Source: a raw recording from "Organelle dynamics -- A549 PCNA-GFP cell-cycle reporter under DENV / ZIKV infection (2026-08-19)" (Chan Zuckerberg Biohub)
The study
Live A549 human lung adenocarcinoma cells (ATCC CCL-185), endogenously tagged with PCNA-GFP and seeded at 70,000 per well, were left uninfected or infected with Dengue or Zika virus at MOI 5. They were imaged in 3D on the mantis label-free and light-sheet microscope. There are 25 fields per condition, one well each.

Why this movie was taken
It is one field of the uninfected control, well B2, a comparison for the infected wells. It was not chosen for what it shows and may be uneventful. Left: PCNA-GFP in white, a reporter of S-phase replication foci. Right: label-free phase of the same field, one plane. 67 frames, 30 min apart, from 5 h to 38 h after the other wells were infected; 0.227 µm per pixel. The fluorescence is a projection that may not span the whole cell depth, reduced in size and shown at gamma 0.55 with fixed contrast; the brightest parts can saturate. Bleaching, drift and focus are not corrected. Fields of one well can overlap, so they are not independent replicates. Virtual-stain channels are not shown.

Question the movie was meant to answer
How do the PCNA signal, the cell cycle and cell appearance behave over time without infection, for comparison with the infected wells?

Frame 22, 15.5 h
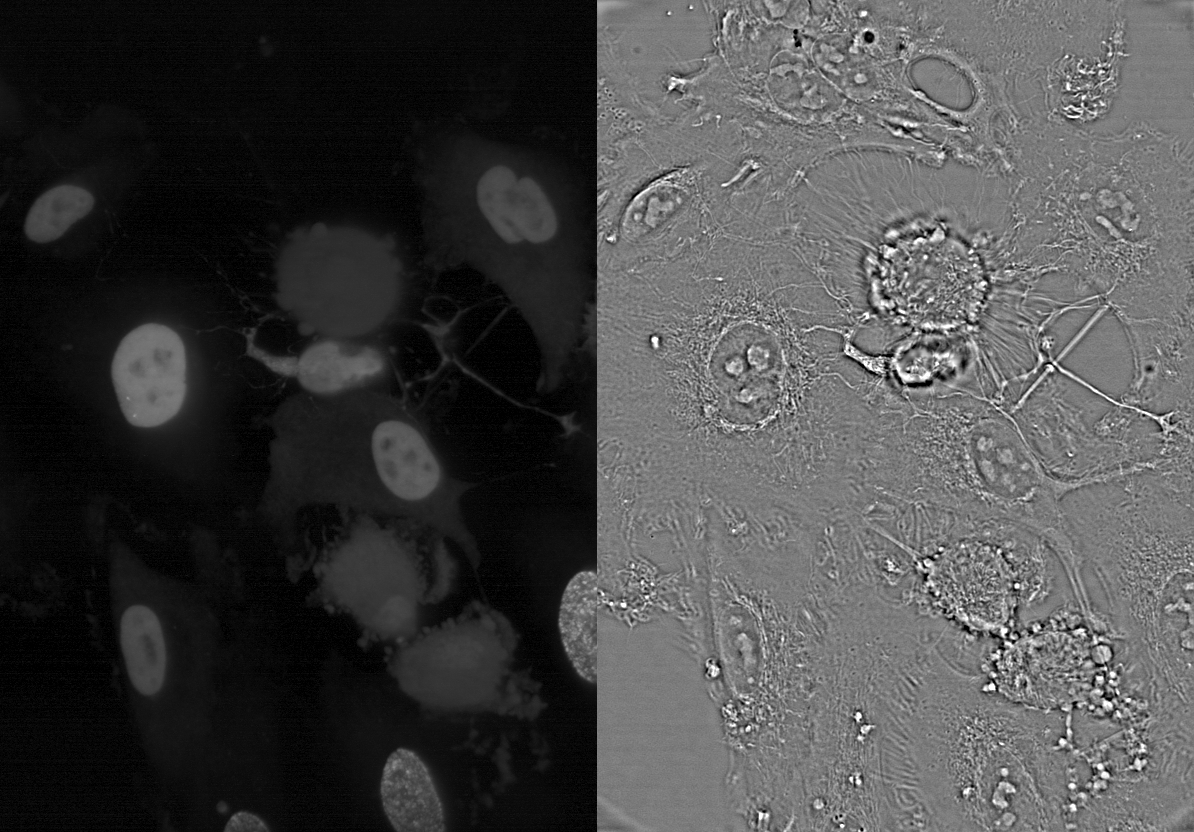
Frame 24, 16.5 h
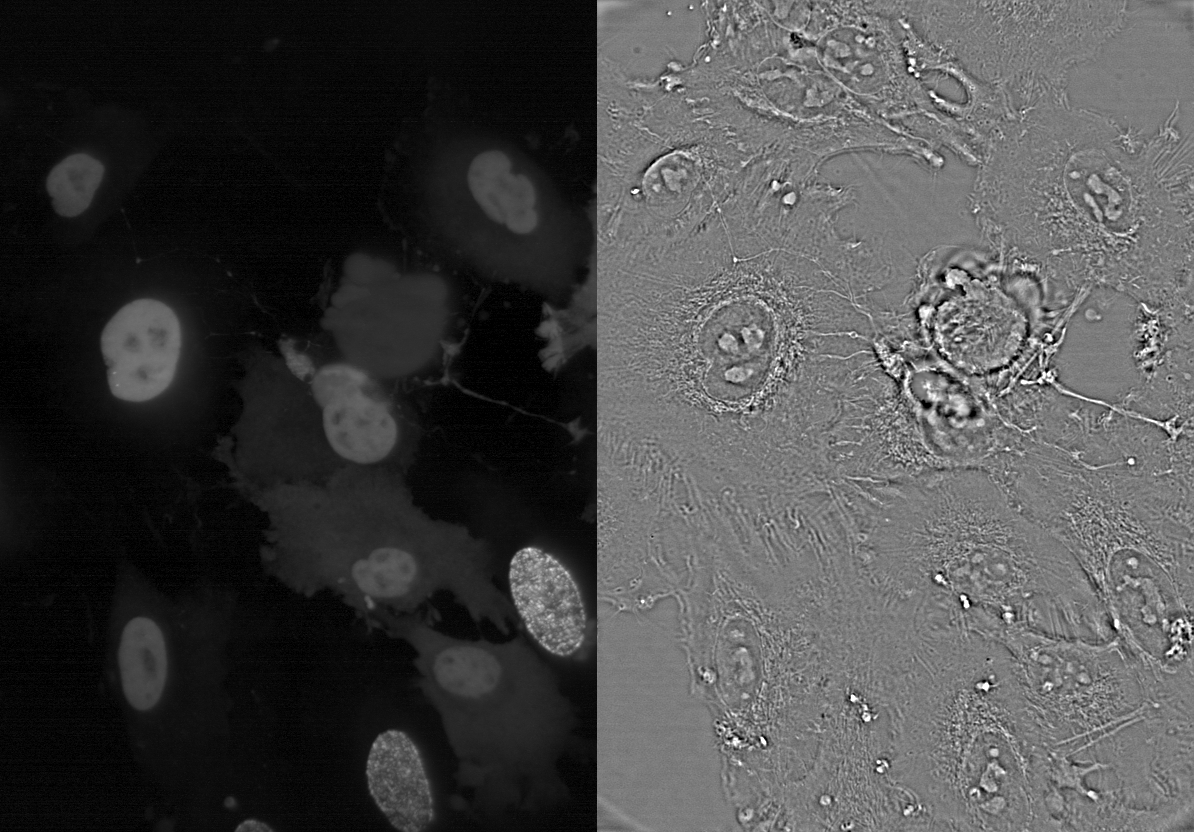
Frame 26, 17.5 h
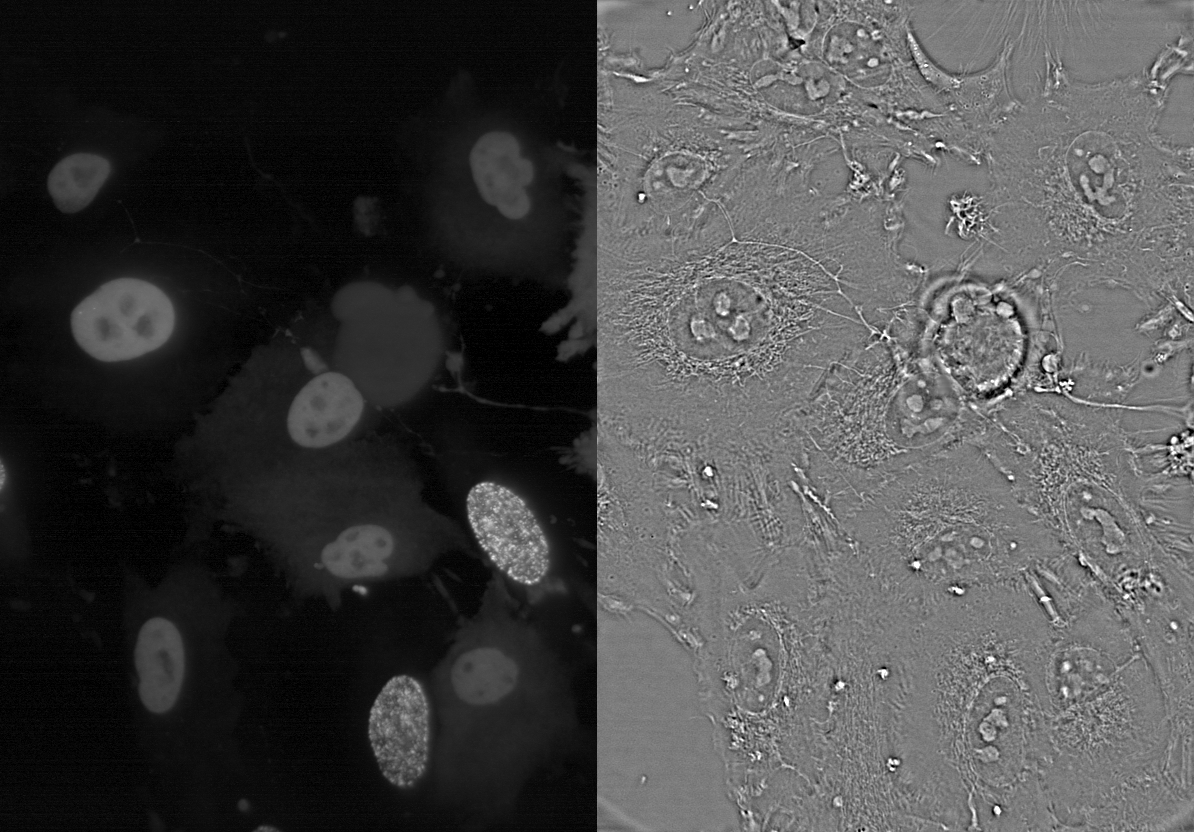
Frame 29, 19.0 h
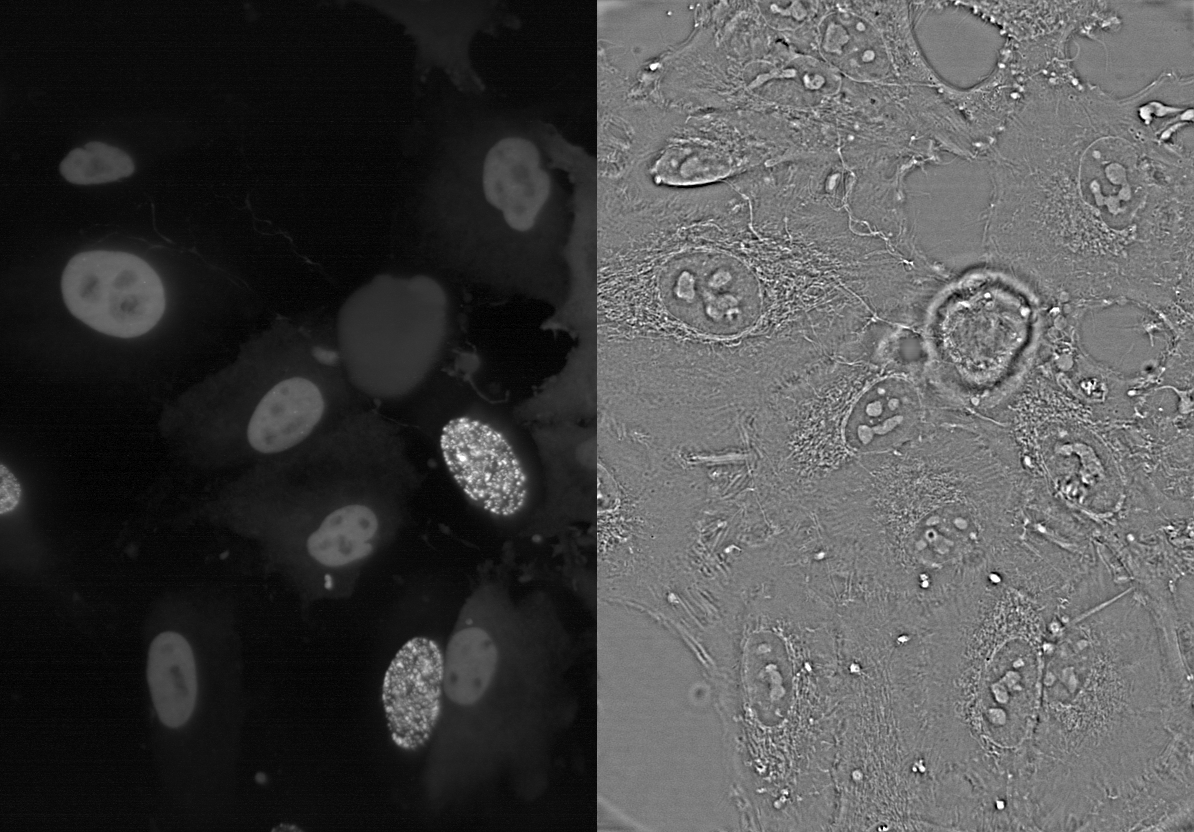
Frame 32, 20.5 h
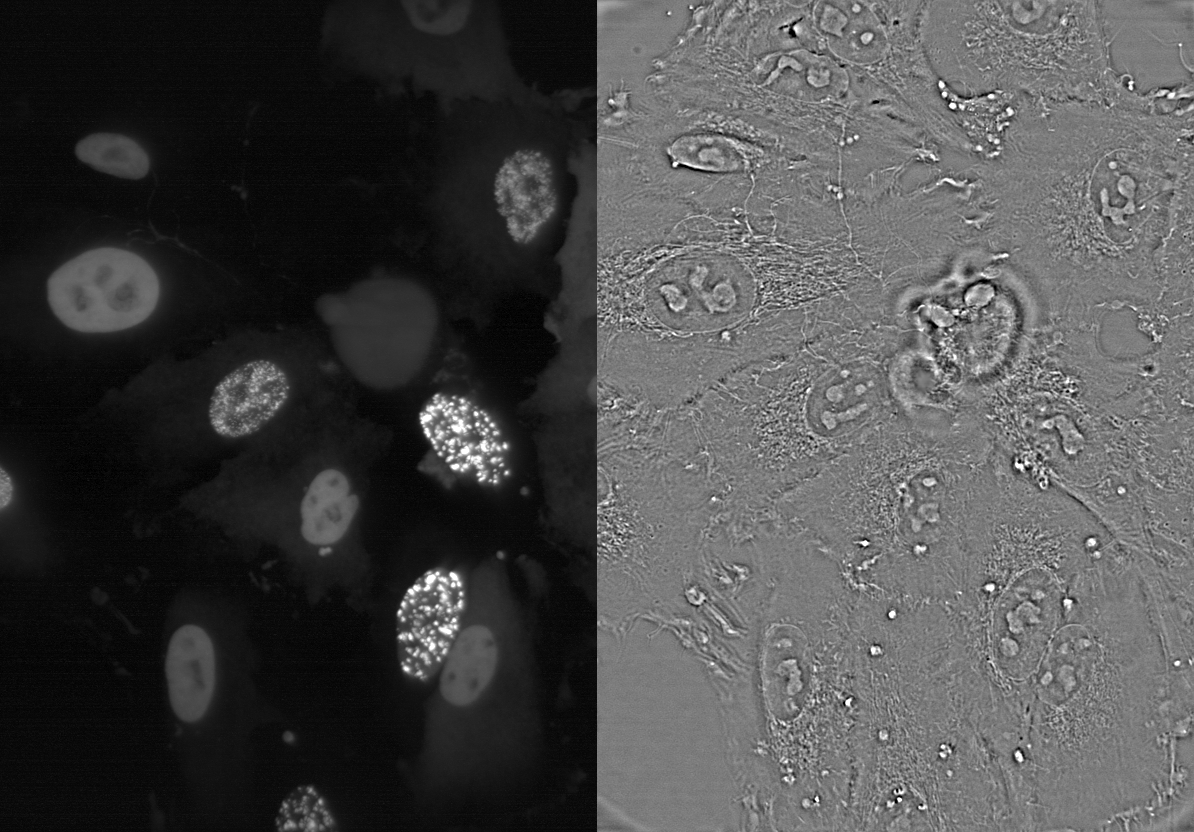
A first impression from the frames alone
Mitotic hold of about 13 h, exit with a fragmented nucleus, then death-like blebbing about 6.5 h later. Seen: the cell loses its nuclear outline by 15.5 h and stays round with PCNA throughout until 28.0 h. It then rebuilds one lobed nucleus plus many small PCNA-filled bodies, survives as a flat cell, and collapses into blebs at 35.0 h. Neighbours divide within 1-2 h, one of them in contact with it, so the fault is cell-specific. Known: long mitotic delays can end in slippage, micronucleation and delayed death. Inferred: slippage combined with very unequal cleavage. An untreated control cell therefore shows multinucleation, blebbing and death that could be scored as a viral effect in the infected wells.

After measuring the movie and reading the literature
Untreated cell rounded 13 hours, then apparently died
In the uninfected control, one lung cancer cell out of at least seven seen entering division in the field stayed rounded, apparently stuck in division, for 13 to 14 hours, came out with a fragmented nucleus, and collapsed as if dying about six hours later.

What cannot be tested comes first. There is no DNA, spindle, cyclin or death signal and no raw z-stack, so arrest, chromosome scatter, cleavage and death are inferences from one cell.

The first reader's event is real. One cell in the uninfected well, among at least seven seen entering division in this field, loses its nuclear boundary between 15.0 and 15.5 h and stays round with dispersed PCNA until 28.5 h. Nuclei are back at 29.0 h. The hold is 13-14 h. The other six divided within a frame or two; one touching the held cell went from nucleus to plate to daughters within an hour.

Exit is abnormal. At 28.5 h a ball about 11 µm wide lies beside a large spreading body, and half an hour later nuclear bodies appear in both, many of them in the large one. This favours delayed, failed segregation with some unequal cleavage over pure slippage. The large cell is flat until 34.5 h, blebbing at 35.0 h and a phase-bright ball at the end. Death is likely, not shown.

Could the processing produce it? Projection could overlay the small nuclear body on the ball, and an incomplete depth range or defocus could hide a plate. It is unlikely to hide a nucleus about three times brighter than the cytoplasm for 26 frames, while the separate phase plane also shows a round cell without nuclear outline. Gamma and contrast do not create rounding. The 30 min interval leaves the exit step seen once.

Before rounding, the nucleus had a micronucleus-like body and no S-phase pattern for 10 h in viewed frames. Measured neighbours divided about 3.5 and 5-5.5 h after their last foci. This suggests an earlier fault but does not show one: another cell stayed diffuse 20 h without rounding, a budded nucleus in another control field seems to have divided normally, and the focal nucleus was dimmer than cells just past S phase, so its phase is uncertain.

Plate contrast was low in 22 of 26 frames and not in 4. Size measurements conflict. A flat dengue-well cell with PCNA kept out of its nuclear areas warns that dispersal alone is not mitosis.

No hold was confirmed in five other movies, with several shorter tracks uninspected. The nearest paper opened reports drugged A549 exiting after a mean 18.6 h. What remains is a single untreated example of a known kind, and a caution: fragmented nuclei, blebbing and apparent death occurred in this control field, so they need a baseline count before being scored as viral.

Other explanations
1. Classical slippage, the small piece being a bleb or cytoplast (about 30%). For: blebs throughout the hold. Against: a PCNA-positive body appears in the piece at the same frame as the main nuclei, though projection overlap cannot be excluded.
2. Light stress as contributor (about 25%). For: strong illumination prolongs mitosis. Against: 6 other divisions under the same light were fast; a micronucleus-like body was present at frame 1. Untested: no low-light control.
3. Non-mitotic rounding with PCNA leaving the nucleus (about 8%). For: the dengue-well cell above. Against: nuclei rebuild, import PCNA, and the cell re-spreads.
4. Two cells confused (under 3%). Against: every frame 17-67 viewed; the dividing neighbour's daughters are seen separately.
5. Effect of the degenerating neighbour in contact before rounding (about 5%). One case, untested.
6. Cell already tetraploid. Untestable without a DNA signal; the size measurements conflict, so not assessed.
7. The history foretold the failure. Against: in control 0098 a nucleus with a bud at frames 1 and 7 seems to have divided into two by about frame 13 (not tracked frame by frame), and in the main field a cell diffuse for 20 h after S phase never entered mitosis.

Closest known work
Nearest: PMC3006339 (passages opened): A549 arrested with a kinesin-5 inhibitor slip out after a mean 18.6 h (measured with a caspase inhibitor present), with fewer than 10% dying during arrest under the drug alone. Same line, same order of hold and exit; differs in being drug-induced.
PMC6679434 (passages opened): HeLa cells with a kinetochore-positive micronucleus spend 28.8% longer in mitosis, and micronucleated cells die more. Far smaller delay, other line.
PMC4562906 (passages opened): Ras-activated fibroblasts show prolonged arrest and slippage to highly multinucleated cells without a spindle poison; many survive for days, and this type was not seen in its controls.
PMC10620154 (passages opened): high light lengthens RPE1 mitosis from about 20 to 29 min.
PMC6505630 (search result only): chromosomes in micronuclei missegregate at the next division.
Left as new: one untreated example of this sequence in A549 PCNA-GFP cells; no new mechanism.

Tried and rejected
Plate contrast inside the sphere: mostly low but overlapping with normal divisions, and one comparison point (frame 21) missed its cell. Sphere size: two measurements disagree, claim dropped. Disc tracking failed after about frame 41. Backward tracking of the focal nucleus before frame 19 and of two other dividing cells failed, so the early history rests on viewed frames. In one tracked neighbour, merging with adjacent cells affected several frames. Detector false positives included flat daughters (for example main frames 48-54), so track length alone is not a hold. Micronuclei in other cells were not counted. Fields of one well were not treated as independent.

